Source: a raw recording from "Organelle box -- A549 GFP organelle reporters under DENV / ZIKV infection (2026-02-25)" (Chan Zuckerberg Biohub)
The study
Live A549 human lung adenocarcinoma cells, each well carrying one GFP-tagged organelle marker, were imaged in 3D every 6 h on a spinning-disk confocal in two uninfected wells, a Dengue virus well and a Zika virus well.

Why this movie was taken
It is one of 9 fields of the Dengue virus well (C2) with this marker, collected to compare with Zika (D2) and uninfected (A2, B2) fields; it was not chosen for what it shows. Left panel: GFP-tagged MAP1LC3B, a marker for autophagosomes, as a maximum projection that may not span the whole cell depth, gamma 0.7; the brightest parts can saturate. Right panel: label-free phase of the same field, one plane, reconstructed from brightfield. 0.352 µm per pixel. There are only 4 frames, at 0, 6, 12 and 18 h after the first; filming began a few hours after virus was added, dose not given. No channel reports which cells are infected. Contrast is fixed; bleaching, drift and focus are not corrected. Cells can move, divide or detach unseen between frames. Fields of one well may overlap and are not independent replicates.

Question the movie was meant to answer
Do the GFP-MAP1LC3B signal and the cells' appearance in phase change over 18 h in a Dengue virus well, and if so, how and in which cells?

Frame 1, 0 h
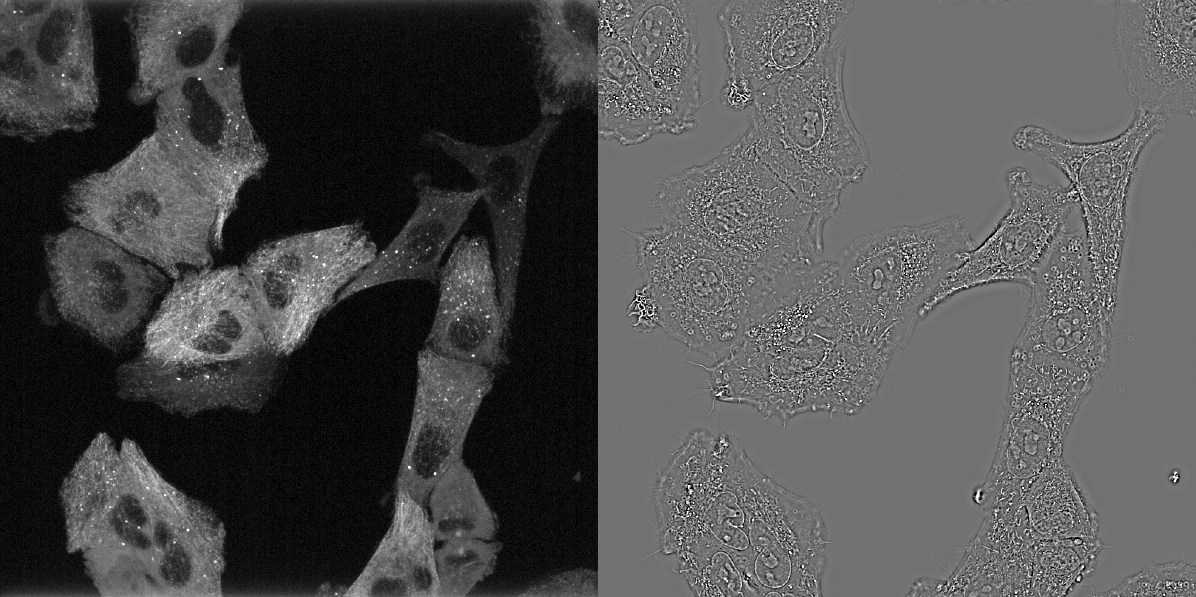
These A549 lung epithelial cells carry GFP-MAP1LC3B, a reporter of autophagy. LC3 normally waits in the cytosol; when autophagy starts, it is coupled to phosphatidylethanolamine on forming autophagosomes, which then fuse with lysosomes and are degraded. Bright puncta therefore count autophagosomes present, and more of them could mean faster formation or slower clearance. In other work, dengue virus remodels the ER into replication sites, induces autophagy that consumes lipid droplets, and cleaves FAM134B to suppress ER-phagy [PMC13392929], so the puncta could change in either direction. With no infection marker, a response cannot be assigned to infected cells.

A few hours after virus addition, most LC3 is still diffuse, with a scatter of small puncta in most cells, consistent with basal autophagy. The brightest cells also show fine fibres running through the cytoplasm and across the nucleus, probably LC3 bound to microtubules, its original namesake partner, rather than autophagosomes. Reporter level differs several-fold between neighbours, probably reflecting expression, so each cell must be compared with itself.

The cells look healthy in phase: spread in loose islands with open space to migrate into, with intact nuclei, clear nucleoli and granular cytoplasm. One pair at the lower end of the chain is finishing division: two bar-shaped daughter nuclei face a furrow that is nearly closed, and LC3 brightens in two spots flanking it, where midzone microtubules would bundle. That supports the microtubule reading of the fibres. Widespread cytopathic damage is not visible.

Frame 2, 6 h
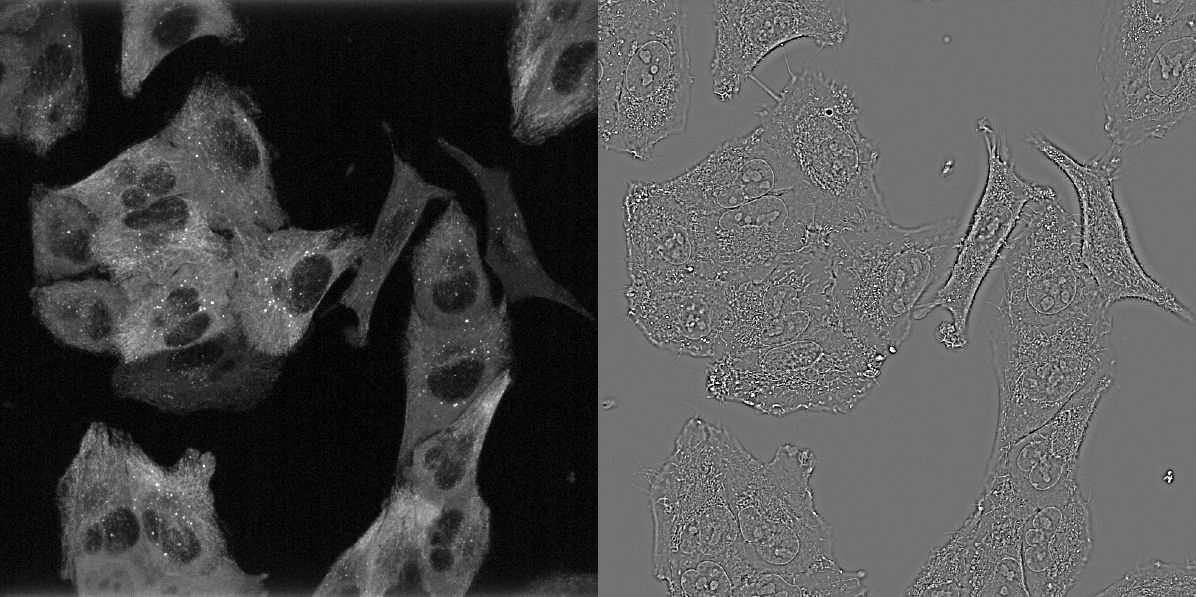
The cells are still migrating and probably dividing, while autophagosomes in some of them gather near the nucleus. In the central island, two bright cells now hold larger, brighter LC3 puncta clustered beside their nuclei, where at 0 h the puncta were smaller and more scattered. In one of them, fibres radiate from the cluster, which supports the microtubule reading and suggests a centrosome there. Dynein typically carries autophagosomes to this region, where lysosomes collect, so transport and fusion explain the change most simply. A general build-up does not: across the field, bright puncta have become sparser, about 3.6 per 1,000 µm² of cell against 4.9 at 0 h. Uninfected fields show similar perinuclear clusters and a similar dip, so neither points to infection.

The dim cell at the island's left edge has been replaced by two similarly dim cells, probably its daughters, although an incoming neighbour is possible. The pair that was completing division in the lower chain has probably spread, with well-formed nuclei, as expected. The two slender cells have separated and narrowed, which looks like migration. Phase shows no rounding or widespread cytopathic damage.

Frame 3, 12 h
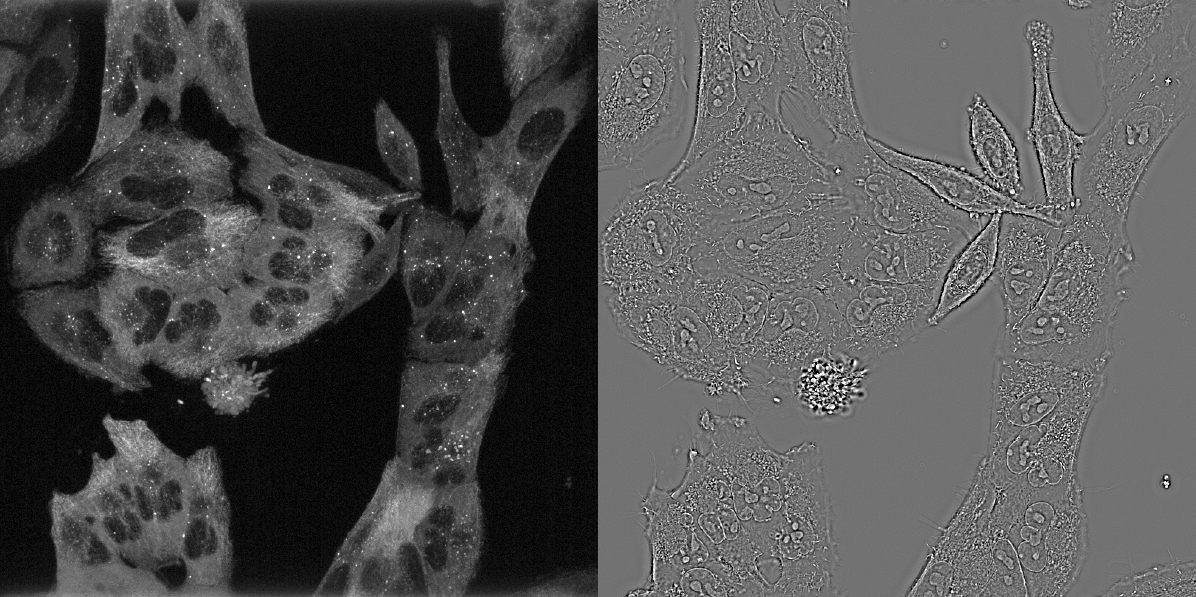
The culture keeps proliferating, but one cell has now rounded up and is blebbing at the island's lower edge. The dimmest cell lay near there at 6 h and is gone, so it may be that cell; yet the rounded cell is about 3.5 times brighter, close to its bright island neighbours, so one of those could have rounded up instead. Its finger-like blebs and coarse, dense phase texture suggest apoptosis, with actomyosin squeezing the cortex, although a blebbing mitotic cell is not excluded. Rounding thickens the cytoplasm, so a brighter LC3 signal need not mean more autophagy. An uninfected field also contains a rounded, blebbing pair at this time, so a single such cell cannot be pinned on dengue.

The two slender cells have given way to four smaller spindle-shaped ones, probably their daughters. The top of the lower chain has gained about two nuclei, by division or arrival, and the island and the lower-left group also seem to hold more, although many nuclei are lobed, which makes counting uncertain.

LC3 puncta remain sparse in most cells, and their density over the field is back at its 0 h level. The island's perinuclear clusters are less compact, perhaps because those cells divided, while a cell in the lower chain now carries a denser group beside its nucleus. Autophagosome build-up therefore varies from cell to cell rather than spreading through the field.

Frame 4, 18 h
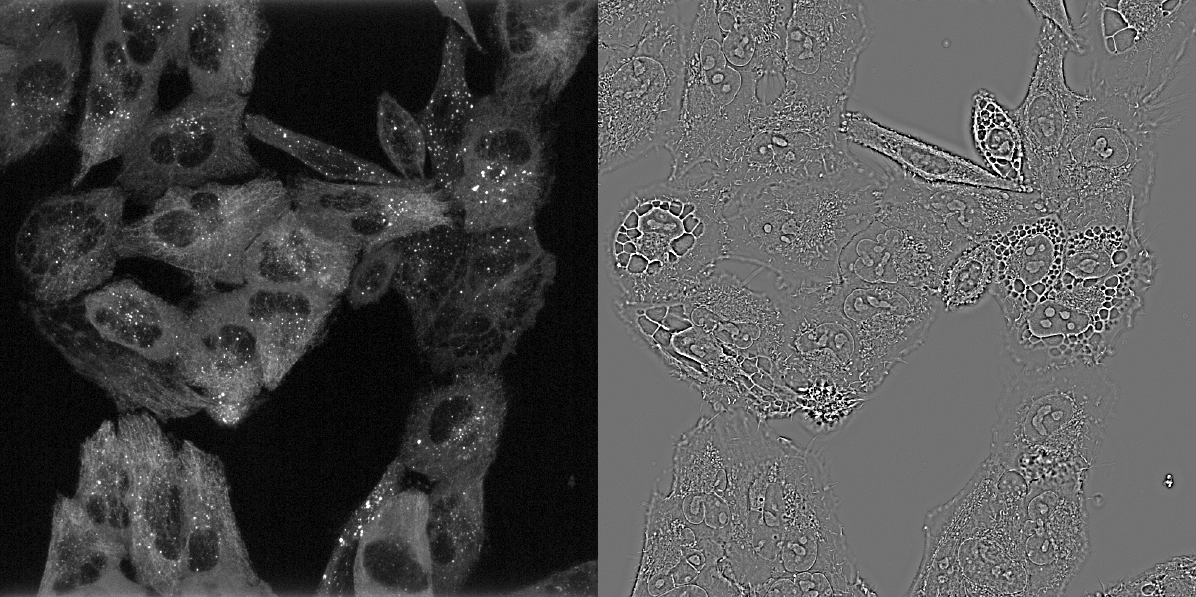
A subset of cells has filled with large, clear vacuoles since 12 h, the first strong change in this field. In phase they pack around still-intact nuclei, from about 2 to 8 µm across, in one cell at the island's left edge, another at its lower left, a cluster of about three at the top of the lower chain, one spindle cell and one at the upper edge, while neighbours remain flat and granular. The two island cells lie where the dim probable sisters lay earlier. The vacuolated cells are rather dim in GFP-MAP1LC3B; many vacuoles appear as dark gaps in the diffuse LC3 without clear rims, so these are probably swollen ER or endolysosomes rather than giant autophagosomes. The related Zika virus can cause extensive ER-derived vacuolation [PMC6971992], but stress could also do so. Uninfected fields at this time show no such packed vacuoles, whereas another field of this well does, so simple ageing or crowding is unlikely to explain them.

LC3 puncta have become more numerous and brighter in many cells, vacuolated or not: their density has roughly doubled, from 4.7 to 9.3 per 1,000 µm², while it stays nearly flat in uninfected fields. Autophagosomes are therefore accumulating, through induction or blocked clearance. An effect of infection is plausible, but no cell is marked as infected and one well could differ for other reasons.

Where the blebbing cell lay, a dense, coarse body remains without obvious daughters, favouring death over mitosis. A second coarse patch, weak in GFP, covers the lower chain where a lobed nucleus lay at 12 h; it may be another dying cell or debris.

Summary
GFP-MAP1LC3B reports autophagy: LC3 moves from the cytosol onto autophagosomes, which are then cleared in lysosomes. Puncta therefore reflect the balance of formation and clearance. At 0 h these A549 cells held mostly diffuse LC3 with sparse puncta, probably basal autophagy; the brightest cells had probably microtubule-bound fibres, and one pair finishing division had LC3 beside its furrow. At 6 h two island cells gathered larger puncta beside their nuclei, as expected if autophagosomes are carried to the lysosome-rich centre, although puncta over the field were slightly sparser. By 12 h those clusters had loosened, another cell carried one, and the field was back at its 0 h level. Cells migrated and divided, and one cell rounded and blebbed at 12 h, leaving a dense body by 18 h, probably by death. The largest change came between 12 and 18 h: puncta density roughly doubled, and a subset of cells filled with clear vacuoles around intact nuclei. Most cells stayed spread and attached, so the culture was stressed in places rather than destroyed.

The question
Yes, both signals change, mainly between the 12 h and 18 h frames, but the cause is not shown. Bright LC3 puncta go from 4.9, 3.6 and 4.7 to 9.3 per 1,000 µm² of cell, in many cells, vacuolated or not. In phase, large vacuoles appear only in a subset: two cells at the island's left side, about three at the top of the lower chain, a spindle cell and one at the upper edge. Three fields from the two uninfected wells, two of them overlapping, show neither change: puncta density stays nearly flat after 12 h and no cell has packed vacuoles. A second field of this dengue well shows both (puncta 5.7 to 8.6, and a few vacuolated cells). A Zika field also gains puncta (5.1 to 8.0) and has dying cells. This makes a virus-associated change likely, but there is one well per virus, so well effects remain possible, and no marker shows which cells are infected. Puncta cannot distinguish induction from blocked clearance. Four frames leave onset uncertain by up to 6 h.

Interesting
1. The vacuoles lack clear LC3 rims and surround intact nuclei. They could be swollen ER, as described for Zika [PMC6971992], or endolysosomes. I am fairly confident they are not giant autophagosomes, but unsure of their origin. Test with ER and LAMP1 markers plus dextran uptake, then stain the same cells for dengue NS3 or envelope.

2. Several vacuolated cells adjoin at the top of the lower chain, where nuclei had increased by 12 h, and the two in the island lie where a dim cell's probable daughters lay. This fits shared ancestry, including inherited infection, but also local spread or a shared stress; the spindle cell vacuolated while its probable relatives did not. Confidence is low. Test by tracking lineages at shorter intervals, staining for virus, and comparing clustering with chance across independent wells.

3. Diffuse LC3 is weaker at 18 h while puncta brighten: median cell signal falls by about a third over 18 h here, against 10 to 18% in the uninfected fields. Cytosolic LC3 may be moving onto membranes, but the second dengue field falls only about 9% while gaining puncta, so bleaching, vacuoles displacing cytosol, flattening or lower expression may explain much of it; confidence is low. Test with LC3-II blots with and without bafilomycin, a tandem mCherry-GFP-LC3 reporter, and a lipidation-dead G120A mutant.

